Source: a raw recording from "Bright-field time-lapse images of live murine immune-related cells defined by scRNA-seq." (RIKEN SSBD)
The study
The depositors filmed single live mouse cells, then isolated each with an automated cell picker and profiled it by single-cell RNA sequencing, which gave its type. One set covers three cell lines (T cell, leukemia, hematopoietic progenitor), apparently imaged as a mixture (inferred from the file name); the other covers primary blood CD4+ T, CD8+ T and B cells.

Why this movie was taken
It is one recording of many, made to pair label-free images with a sequenced cell type; it was not chosen for any event. This cell was assigned to the T cell line. No treatment or control is recorded; medium, temperature and substrate are unknown. Greyscale transmitted light, one focal plane, 20x objective, no reporter: brightness is optical contrast and depends on focus. 30 frames, 1 min apart, 0 to 29 min. The field is a 32 x 32 µm crop, enlarged 4x to 400 x 400 pixels (0.08 µm per pixel as shown; original sampling 0.32 µm), with fixed contrast and no averaging. The crop appears re-centred on the cell in each frame (inferred), so travel across the dish cannot be read.

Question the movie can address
What do the cell's outline, size, surface and internal texture look like over 29 min, and do they change?

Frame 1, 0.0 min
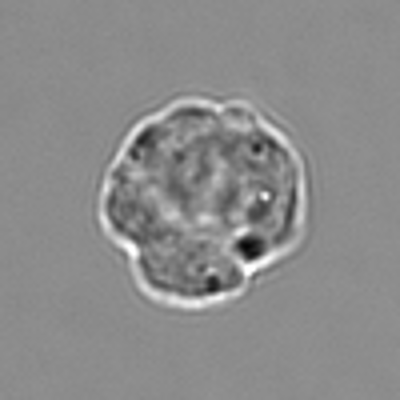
This is a single live mouse cell that sequencing later assigned to a T cell line. Such a cell carries a large nucleus in a modest rim of cytoplasm with mitochondria, lysosomes and lipid droplets. Beneath its membrane lies a thin actin-myosin cortex, whose tension tends to round the cell; in other lymphoid cells, where the cortex weakens or detaches, internal pressure pushes out blebs or broad lobes within seconds to a minute or so. Without stain or stimulus, the recording asks how stable this outline and interior are over 29 min, and one-minute sampling may miss the fastest events.

The cell starts intact but not at rest as a sphere. It spans about 16 µm, well above a small resting lymphocyte and in keeping with a growing line. One broad lobe, about 9 µm wide, bulges between two notches, and a smaller, paler bulge sits on the opposite side. The large lobe already holds granular cytoplasm, so it is probably an established protrusion rather than a newly inflated clear bleb; early cytokinesis is less likely given its unequal size. The mottled centre is probably the nucleus, though its border is unclear. A dense body about 2 µm across near one notch could be a vacuole or lipid droplet, since its darkness depends on focus.

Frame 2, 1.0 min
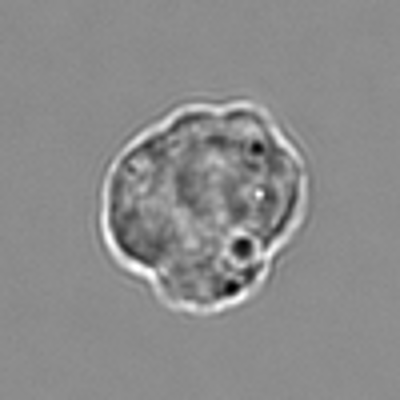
The cell is remodelling its edge while keeping its size, so the large lobe is mobile rather than fixed. Both of its notches have moved about 2 µm the same way around the periphery, and a dense granule inside has shifted about 1.5 µm with them. The lobe stays roughly 9 µm wide, with the main body's flank filling in behind it. Two granules on the neighbouring side of the body barely moved, which argues against the whole cell simply turning in the plane, though a tilt remains possible. Probably the cortex contracts at the trailing side and yields at the leading side, as in the circling protrusions of other blebbing cells, but one interval cannot establish that.

The small opposite bulge has widened, probably as cytoplasm is pushed under a weak patch of cortex. The large dense body hardly moved and now looks round with a crisp halo, which favours a droplet or vacuole over a membrane fold, although focus contributes.

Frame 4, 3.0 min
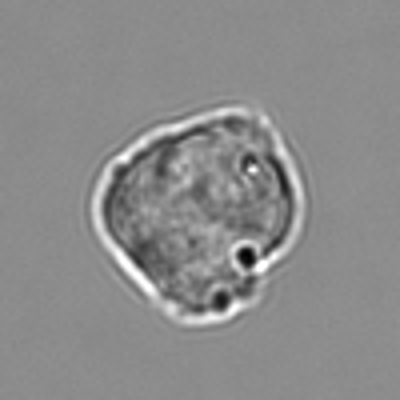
The cell keeps reshaping its edge, but the two sides behave differently. At the pale opposite bulge, the membrane swells outward by about 1 µm by 2 min into a shallow cap over a curved inner line, then flattens to a low corner by 3 min. That rise and fall fits a bleb: cytoplasm probably lifts the membrane where the cortex is weak, and a rebuilt actin-myosin layer then pulls it in. The inner line could be the old cortex, though an overlapping edge would look similar.

The large lobe stops moving around the periphery: its notches hold nearly still to 2 min, so the suggested circling is not supported. By 3 min one notch has smoothed into a straight flank, while the other stays sharp beside the large dense body. The lobe is therefore probably merging with the body on one side, with tension still pinching the other. Overall span stays near 16–17 µm. A rounded central region clear at 2 min blurs by 3 min, probably from tilt or focus rather than nuclear change.

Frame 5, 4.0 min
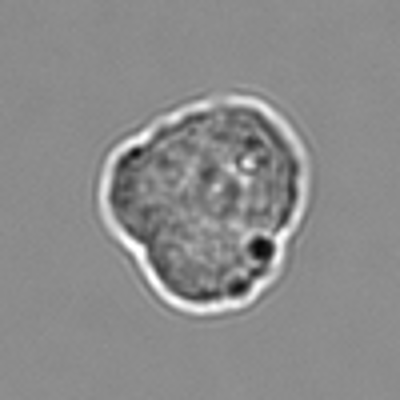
The cortex is still redistributing its tension: the pinch beside the large dense body relaxes while another appears across the cell. By 4 min that sharp notch is only a shallow dip, and the membrane bulges past it. The dense body and its smaller neighbour shift together by about 1.5–2 µm relative to the bright-centred granule in the main body, leaving the larger one just beneath the membrane. Cytoplasm flowing into the yielding edge probably carried them, though a tilt could contribute.

On the opposite flank, the edge that was straight at 3 min now indents, so my suggestion that the lobe was merging with the body there does not hold. The pale corner refills into a rounded shoulder with a line inside its edge, consistent with renewed blebbing at a weak patch. The cell still spans about 16–17 µm, which favours internal redistribution over swelling. The dense body's slightly larger appearance could be focus alone.

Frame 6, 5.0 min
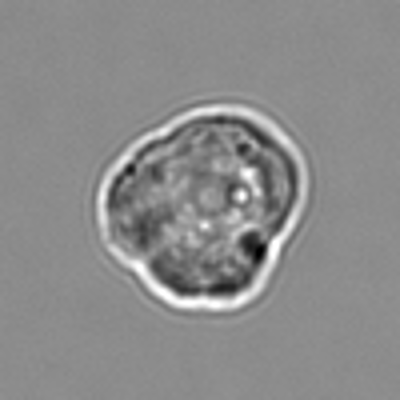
The cell is still remodelling, and a distinct cytoplasmic layer now lies under the membrane between the pale shoulder and the large dense body. A dark curved inner line stands roughly 1.5–2 µm inside the edge there, enclosing a paler crescent. The outer edge hardly advances while the inner boundary appears deeper, so this is not simply a new outward bleb. Granule-poor cytoplasm may separate the membrane from an older cortical layer, but overlapping folds or a tilted cell would look similar.

Beside the dense body, the membrane that bulged past it at 4 min has drawn back and the pinch is clearer, so that relaxation was brief, probably because the cortex tightened again. The body now looks elongated with two lobes; rotation or overlap with its smaller neighbour is likelier than deformation of a stiff droplet. A pale central disc about 2 µm wide could be a nucleolus, newly in focus. The span stays near 16–17 µm, with no sign of swelling.

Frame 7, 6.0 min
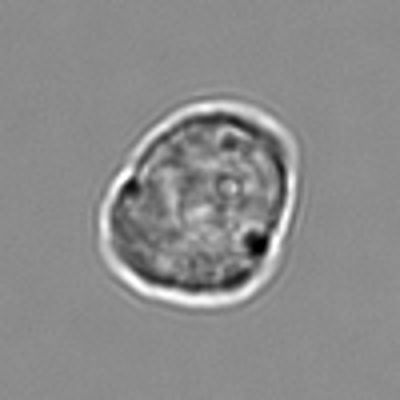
The cell is relaxing one constriction while pinching elsewhere, so its three-lobed outline has become a simpler one with a broad lobe. The indentation on the flank across from the large dense body has smoothed out, and the one beside that body is shallower. A sharper notch now marks the far side, next to a small dark granule that has shifted about 1.5 µm along the edge. Cortical tension has probably redistributed. These two notches lie roughly opposite each other, but they are too shallow to indicate cytokinesis.

The cytoplasmic layer noted at 5 min has thinned as the outer membrane drew in by about 1 µm, while a small pale corner bulges beside it. Retraction by a rebuilt actin-myosin cortex fits, although tilt could also hide the layer. The dense body is compact again, favouring overlap over deformation. The pale central disc has disappeared and the bright-centred granule has dimmed, so focus or tilt changed and the nucleolus reading remains unconfirmed.

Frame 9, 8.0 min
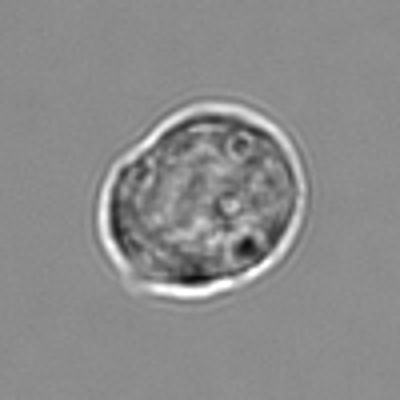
The cell is moving its constrictions around the edge again, and the flank that carried the dense body has rounded out. By 7 min the membrane beside that body swells past the old pinch, and by 8 min it forms a smooth curve with the body about 2–2.5 µm inside it. A shallow dip now lies several micrometres along the edge, over a dark patch under the membrane. The opposite notch shifts about 2 µm in the same rotational sense. This partly revives the circling I set aside at 3 min. From 7 to 8 min the dense body, the bright-centred granule and a peripheral granule also turn this way, by roughly 14° together, which accounts for much of the opposite notch's shift but not for the longer displacement of the first pinch. Probably cortex contracts on one side and yields on the other, though one pinch may have closed as another opened.

The layered shoulder has been smoothed into the round flank, consistent with cortical rebuilding. A faint corner, about 1.5 µm wide, now protrudes from the large lobe, possibly a new bleb. The cell is clearly elongated, about 14 by 17 µm, without swelling.

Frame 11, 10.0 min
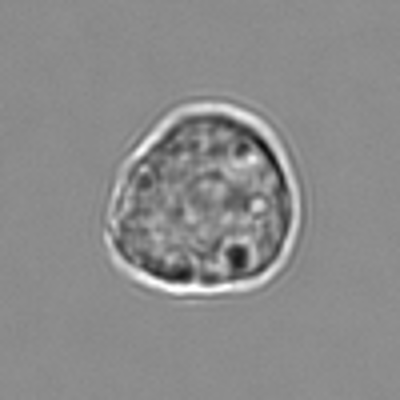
The cell is rounding up: its constrictions relax and its large lobe merges into a blunt, nearly triangular outline. By 9 min the notch opposite the dense body has opened into a nearly straight flank, which stays in place to 10 min with only a trace of concavity. The notch relaxes rather than travelling on, so this interval does not support the circling I revived at 8 min.

The faint corner on the lobe broadens into a pale cap at 9 min, then is gone by 10 min, as expected of a bleb refilled with cortex and pulled in. About 4 µm along the edge, the membrane now looks doubled and ends in a small point, probably a new bleb or fold.

Between 9 and 10 min the bright-centred granule moves about 2 µm outward while the dense body shifts about 1 µm the other way. Rolling of the cell or internal flow could explain this. The span is about 15–16 µm, with no sign of swelling.

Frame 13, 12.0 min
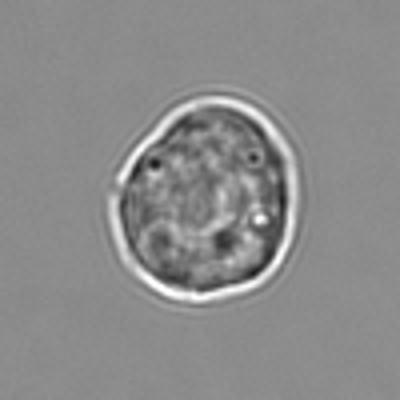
The cell tightens its cortex again, so the rounding at 10 min was only a pause. By 11 min three indentations pinch the outline: one beside a dark granule, setting off a broad cap at the end away from the dense body; one on the bright-centred granule's flank; and one near the dense body. By 12 min all three are shallower, and the flank indentation has nearly gone. The other two fade where they formed, which fits local contraction and relaxation better than a circling wave.

The doubled membrane and its point are a plain corner by 11 min, as if a bleb or fold was pulled in. At 12 min a small step interrupts the edge nearby, perhaps a new fold.

By 11 min several peripheral granules shift about 1–1.5 µm in the same rotational sense, by roughly 13–19°, then hold nearly still. Meanwhile the dense body moves inward by about 1.5 µm over the two minutes and blurs, so turning probably combines with tilt or flow. An oval about 4 µm wide, clearest at 11 min, may be part of the nucleus. The span stays about 15–16.5 µm, without clear swelling.

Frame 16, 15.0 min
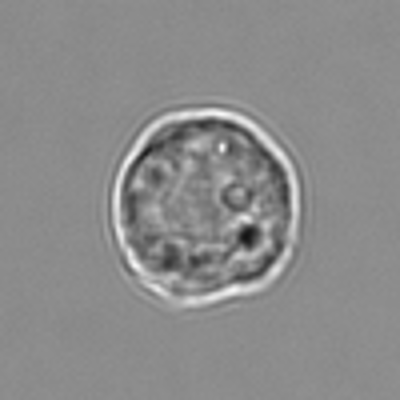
The cell draws a tapered end back into the body and becomes the roundest it has been so far, though its cortex stays active. This end lies across the cell from the dense body, so it is not the lobe that bulged beside that body at the start. At 13 min it is a narrowing cap with straight flanks. It shortens by 14 min, and by 15 min only a blunt top remains. Cortical tension has probably evened out there. The edge step seen at 12 min is gone by 13 min, so any fold was brief. Another step appears near the dense body at 14 min and is a shallow dip by 15 min, while the edge about 5 µm away looks doubled, perhaps a low bleb or fold.

The bright-centred granule ends about 1.5 µm nearer the centre and opens again into a ring about 2 µm wide, as it did near 9 min. Its changing contrast suggests a round vesicle or droplet passing through focus. The dense body sharpens and moves about 2 µm, mostly after 14 min. Rolling, perhaps with internal flow, fits these shifts. A smoother central area at 15 min may be the nucleus.

The span stays about 15–16.5 µm, but the outline covers roughly a tenth less area than at the start. The cell may have rounded up in height or tilted; one plane cannot show whether it lost volume.

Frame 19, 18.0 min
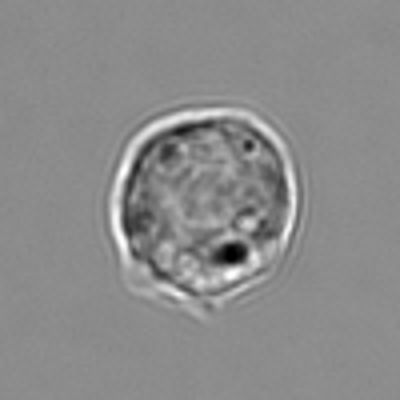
The cell breaks out of its rounded state by blebbing along one side, then turns almost as a unit. At 16 min the cortex is still smooth. By 17 min a pale, granule-free bulge lifts the membrane beside the dense body, with a small corner farther along. By 18 min a cap and a pointed flap, each about 1.5–2 µm tall, stand outside a dark line that still bounds the granular cytoplasm. Clear fluid probably separated the membrane from the cortex, although thin membrane folds would look similar.

From 16 to 17 min most granules swing about 16° one way; by 18 min the ring, dense body and peripheral granules have all turned back by roughly 30–45°, keeping their arrangement. That favours whole-cell rotation over internal flow, so some earlier notch travel may have been turning too. The cause is unknown; drift or bleb contact with the dish could contribute. The pale stretch beside the dense body is carried round with it. The corner, however, would have landed between the flap and the cap, so it must have been reshaped or replaced. Replacement is plausible: in Arp3-depleted T cells a bleb expands over about 19 s and retracts over about 32 s [PMC7028084], well inside one interval here. The main body stays about 15 µm wide, without swelling.

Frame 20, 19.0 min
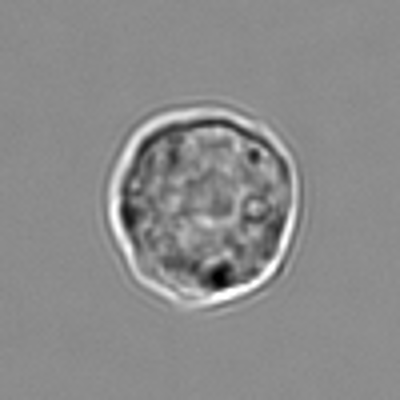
The cell closes its bleb episode within a minute: the cap and pointed flap are gone, and one smooth membrane bounds granular cytoplasm where the clear space had been. A faint inner line survives only along a short stretch, about 0.5–1 µm inside the edge. A rebuilt actin-myosin cortex probably pulled the membrane in while cytoplasm refilled the gap, as in other blebbing cells, although thin folds tilting out of focus would look similar.

The dense body shifts about 2 µm toward that side and now lies just under the membrane, while the ring moves about 1 µm away from it. Their spacing roughly doubles, from 3 to 6 µm, and the ring also nears the small dark granule. The in-plane turn seen by 18 min therefore does not continue; rolling out of the plane or internal flow is likelier. The body remains about 15–16 µm across, so the cell recovers its rounded form without clear swelling.

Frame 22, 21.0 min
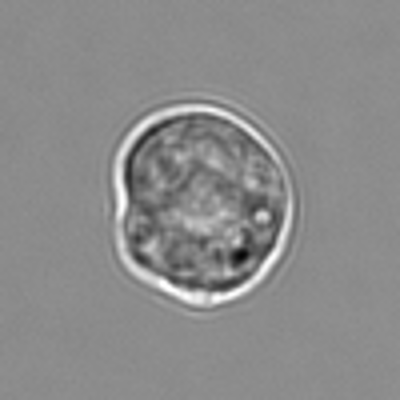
The cell leaves its rounded state by pinching a new place: by 21 min a notch about 0.5–1 µm deep indents the flank opposite the ring, where the edge was still smooth at 20 min. A shallower dip lies between that notch and the blunt end near the dense body. Cortical tension has probably concentrated there, while the far end becomes a smooth dome. At 20 min a thin step, about 1 µm tall, overlaps the edge beside the dense body; it is gone a minute later, so it was probably a small bleb or fold.

The dense body moves about 2.5 µm, mostly along the periphery toward the ring and only about 0.5 µm inward, and their spacing falls from 6 to about 3.5 µm. Between 20 and 21 min a second dark body, by the newly pinched flank, swings about 15° in the same rotational sense as the dense body, opposite to the turn at 18 min. The cell has therefore probably begun to turn back. The ring does not keep pace, becoming a compact bright spot in nearly the same place, and the small dark granule fades, so rolling or flow must contribute as well. The cell still spans 14–16 µm, without swelling.

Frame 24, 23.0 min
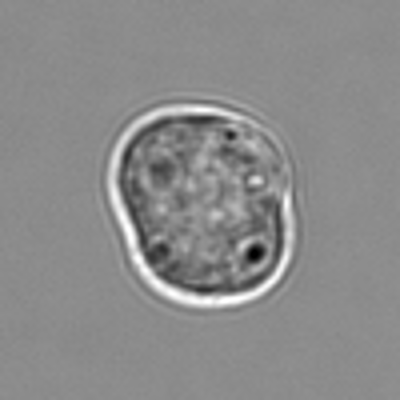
The cell rounds off its far end while the membrane near the ring begins to bulge. The dip beside the old notch and the blunt end are gone by 22 min, leaving a smooth dome, so cortical tension has probably evened out there. The flank beyond the ring is almost straight at 22 min. By 23 min it forms a pale cap about 6–7 µm long, with a faint line inside its edge and a small notch where it meets the dense body's flank. Membrane yielding over a weakened cortex would explain this, although a tilted edge could look similar.

The ring, the dense body, a second dark body and the notch all shift the same way around the cell, by roughly 10–35°. The notch also broadens, so its travel partly reflects turning. The ring–dense body spacing grows again, to nearly 6 µm, and a small dark granule sharpens near the edge, so rolling or internal flow probably adds to the turn. Two shallow constrictions now roughly face each other, too weak to suggest division, and the span stays 15–16 µm.

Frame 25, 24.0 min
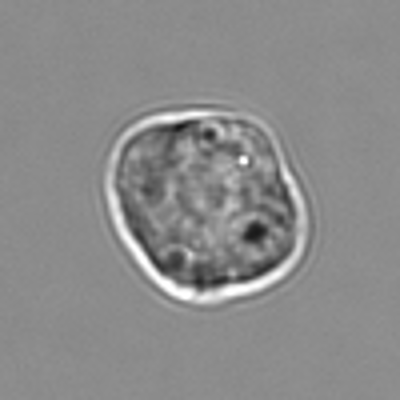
The cell turns almost as a unit while its cortex evens out one constriction and yields at another site. The bright ring, now a compact spot, the dense body, the second dark body and the small dark granule each move about 1.5–2 µm in the same rotational sense, by 12–27° and about 17° taken together. The spot and dense body stay nearly 6 µm apart, so whole-cell rotation fits this minute better than internal flow; its cause remains unknown. It continues the slower turn under way since 20 min, about 50° in all, which roughly undoes the opposite turn at 18 min. The spot sharpens as the dense body blurs, so some tilt is likely.

The notch between the pale cap and the dense body's flank travels with the turn, so its displacement needs no circling contraction. The old notch on the opposite flank has straightened, which probably reflects local relaxation. The cap's inner line is fainter and its edge flatter, consistent with a low bleb being pulled in, while the membrane beside the dense body swells outward, leaving that body nearly 4 µm from the edge. The far dome flattens into a blunt corner. The span stays 15–16 µm, without clear swelling.

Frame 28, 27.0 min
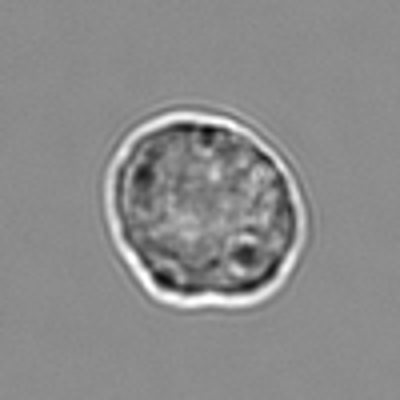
The cell evens out its upper contour and then starts a new pinch elsewhere. The pale cap beside the spot flattens by 25 min, leaving a thin, layered edge and a small step where the notch had been. By 26 min both have merged into a smooth flank, as if a rebuilt actin-myosin cortex had pulled a low bleb or fold flush. Meanwhile the blunt far corner flattens, a small dent appears there at 26 min, and by 27 min it is a broader notch about 0.5 µm deep, roughly 1.5 µm farther from the dense body. That body barely moves in this last minute, so turning alone does not explain the notch's change; local contraction is likelier.

The whole-cell turn stops. From 24 to 25 min the tracked granules shift slightly back, by 2–11°, and over the next two minutes they keep much the same arrangement. The dense body moves about 1.3 µm by 25 min, 1 µm by 26 min and 0.5 µm by 27 min, while the spot dims, brightens and vanishes and the dense body gains a halo, so tilt or focus keeps changing. A dark arc on the notch side might be the nuclear border, but is too brief to confirm. The span stays about 15.5–16 µm, without clear swelling.

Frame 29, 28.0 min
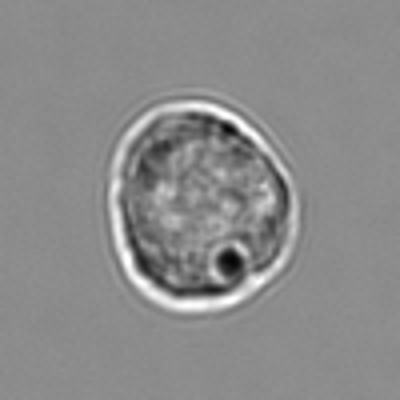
The cell relaxes the pinch formed at 27 min and tightens a new site within a minute. The notch smooths into a rounded end, while a shallow, kinked dent appears on the other side of the dense body, about 2–2.5 µm from its centre. Meanwhile the dense body shifts about 1.4 µm toward the old notch's position, and dark granules around the periphery move in the same rotational sense, roughly 15–20°. The turn would have carried the notch away from the new dent, so local relaxation and fresh cortical contraction explain the change better than rotation.

The cell's long axis swings round in the same sense, by about 20–25°, while its length and width stay near 17 by 15 µm. It has therefore turned with its contents rather than lengthened, with a straight flank and a blunt corner opposite its smoother side. The dense body is now sharp and round with a complete halo, supporting a droplet or vacuole newly in focus. The dark arc has vanished, so the nuclear-border reading stays unconfirmed.

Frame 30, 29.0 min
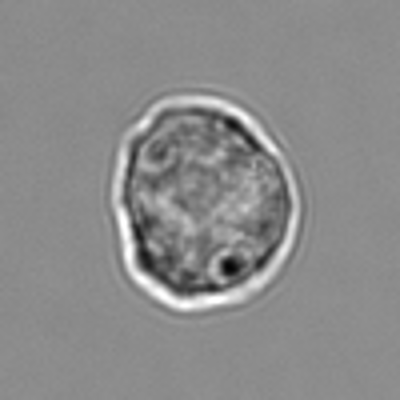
The cell ends the recording still shifting cortical tension: the kinked dent beside the dense body smooths out, while a new notch about 0.5 µm deep pinches the flank about 14 µm away, across the cell. The dense body moves less than 1 µm, so turning cannot carry one dent to the other site. Local relaxation and a separate contraction are likelier. The faint inner line along the newly pinched flank is gone and the edge there has drawn in slightly, which could mean that cortex and membrane came together, though tilt might hide the line.

A dark-centred body with a pale rim now shows near the notch, probably a vesicle newly in focus. A smoother central patch could be nuclear, but its border stays unclear.

The cell still measures about 15 by 17 µm. Its outline area fell by about 15% from the start to 16 min and has since regained more than half of that loss. Rounding up in height and respreading, tilt or a volume change could each produce this in a single plane. The edge keeps remodelling throughout, with no visible division, rupture or sustained swelling; what drives the activity remains unknown.

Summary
A cell of a T cell line keeps its shape through a balance between tension in its thin actin-myosin cortex and internal pressure. Here that balance probably kept shifting locally, since notches formed and relaxed within a minute or a few. At 0 min a broad lobe bulged between two notches; it had merged with the body by about 10 min. The outline had three lobes at 5 min. A different, tapered end, across from the dense body, was drawn in between 13 and 15 min, leaving the roundest shape so far. At 17–18 min pale, granule-free bulges lifted along one side, and by 19 min they were gone. This fits blebbing and retraction by a rebuilt cortex, although folds could look similar. New pinches and a low cap followed at 21–23 min, and another notch at 29 min. Granules turned together by about 39° at 18 min and back by about 50° from 20 to 24 min, so whole-cell turning explains some edge movement; at other times rolling or flow seemed likelier. The outline area fell about 15% by 16 min and recovered to within about 5–7% of its start, without visible division, rupture or sustained swelling.

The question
The movie answers partly. It clearly shows an outline that changes repeatedly: lobed at 0 and 5 min, nearly round at 15–16 min, pinched and capped at 23 min, and slightly elongated with a shallow notch at 29 min. The surface alternates between smooth stretches, notches and brief pale bulges, best seen at 17–19 min. The span stays about 14–17 µm while the area dips and recovers; one plane cannot tell rounding in height from lost volume. The interior stays granular, and a dense body about 2 µm across remains recognisable. Other texture changes mix movement with focus, and the nuclear border is never secure. Two other cells of this line in the same dataset reshape about as restlessly, while one leukemia cell stays round with a nearly constant area, so the activity is not peculiar to this cell; so few cells cannot show what is typical of the type.

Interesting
1. Pinches often fade at one site as others form elsewhere, as at 28–29 min. Cortical tension may be redistributed across the cell rather than travel as a wave. Confidence is moderate for separate sites, low for any link between them. In T cells depleted of Arp3, blebs expand over about 19 s and retract over about 32 s [PMC7028084], so one-minute sampling may miss or merge events. Faster three-dimensional imaging of labelled myosin and membrane, with and without myosin inhibition, would test this.

2. The cell interior turns almost as a unit, by about 39° between 17 and 18 min, then back by about 50° over 20–24 min, and by 15–20° in the first sense between 27 and 28 min. The reversals argue against a single steady current; weak attachment may let the cell turn by cortical activity or irregular drift. The fast turn is secure and the slower return fairly secure, their cause unknown. Uncropped movies with beads in the medium, on adhesive and non-adhesive surfaces, could separate these.

3. The dense body survives the remodelling, while a nearby spot, probably the same one throughout, appears as a ring at 9 and 15 min and as a compact bright point at 12 and 24 min. They may be a lipid droplet and a vesicle. Confidence in their identities is low, because focus changes both. Neutral-lipid and lysosome dyes with focal stacks would identify them.

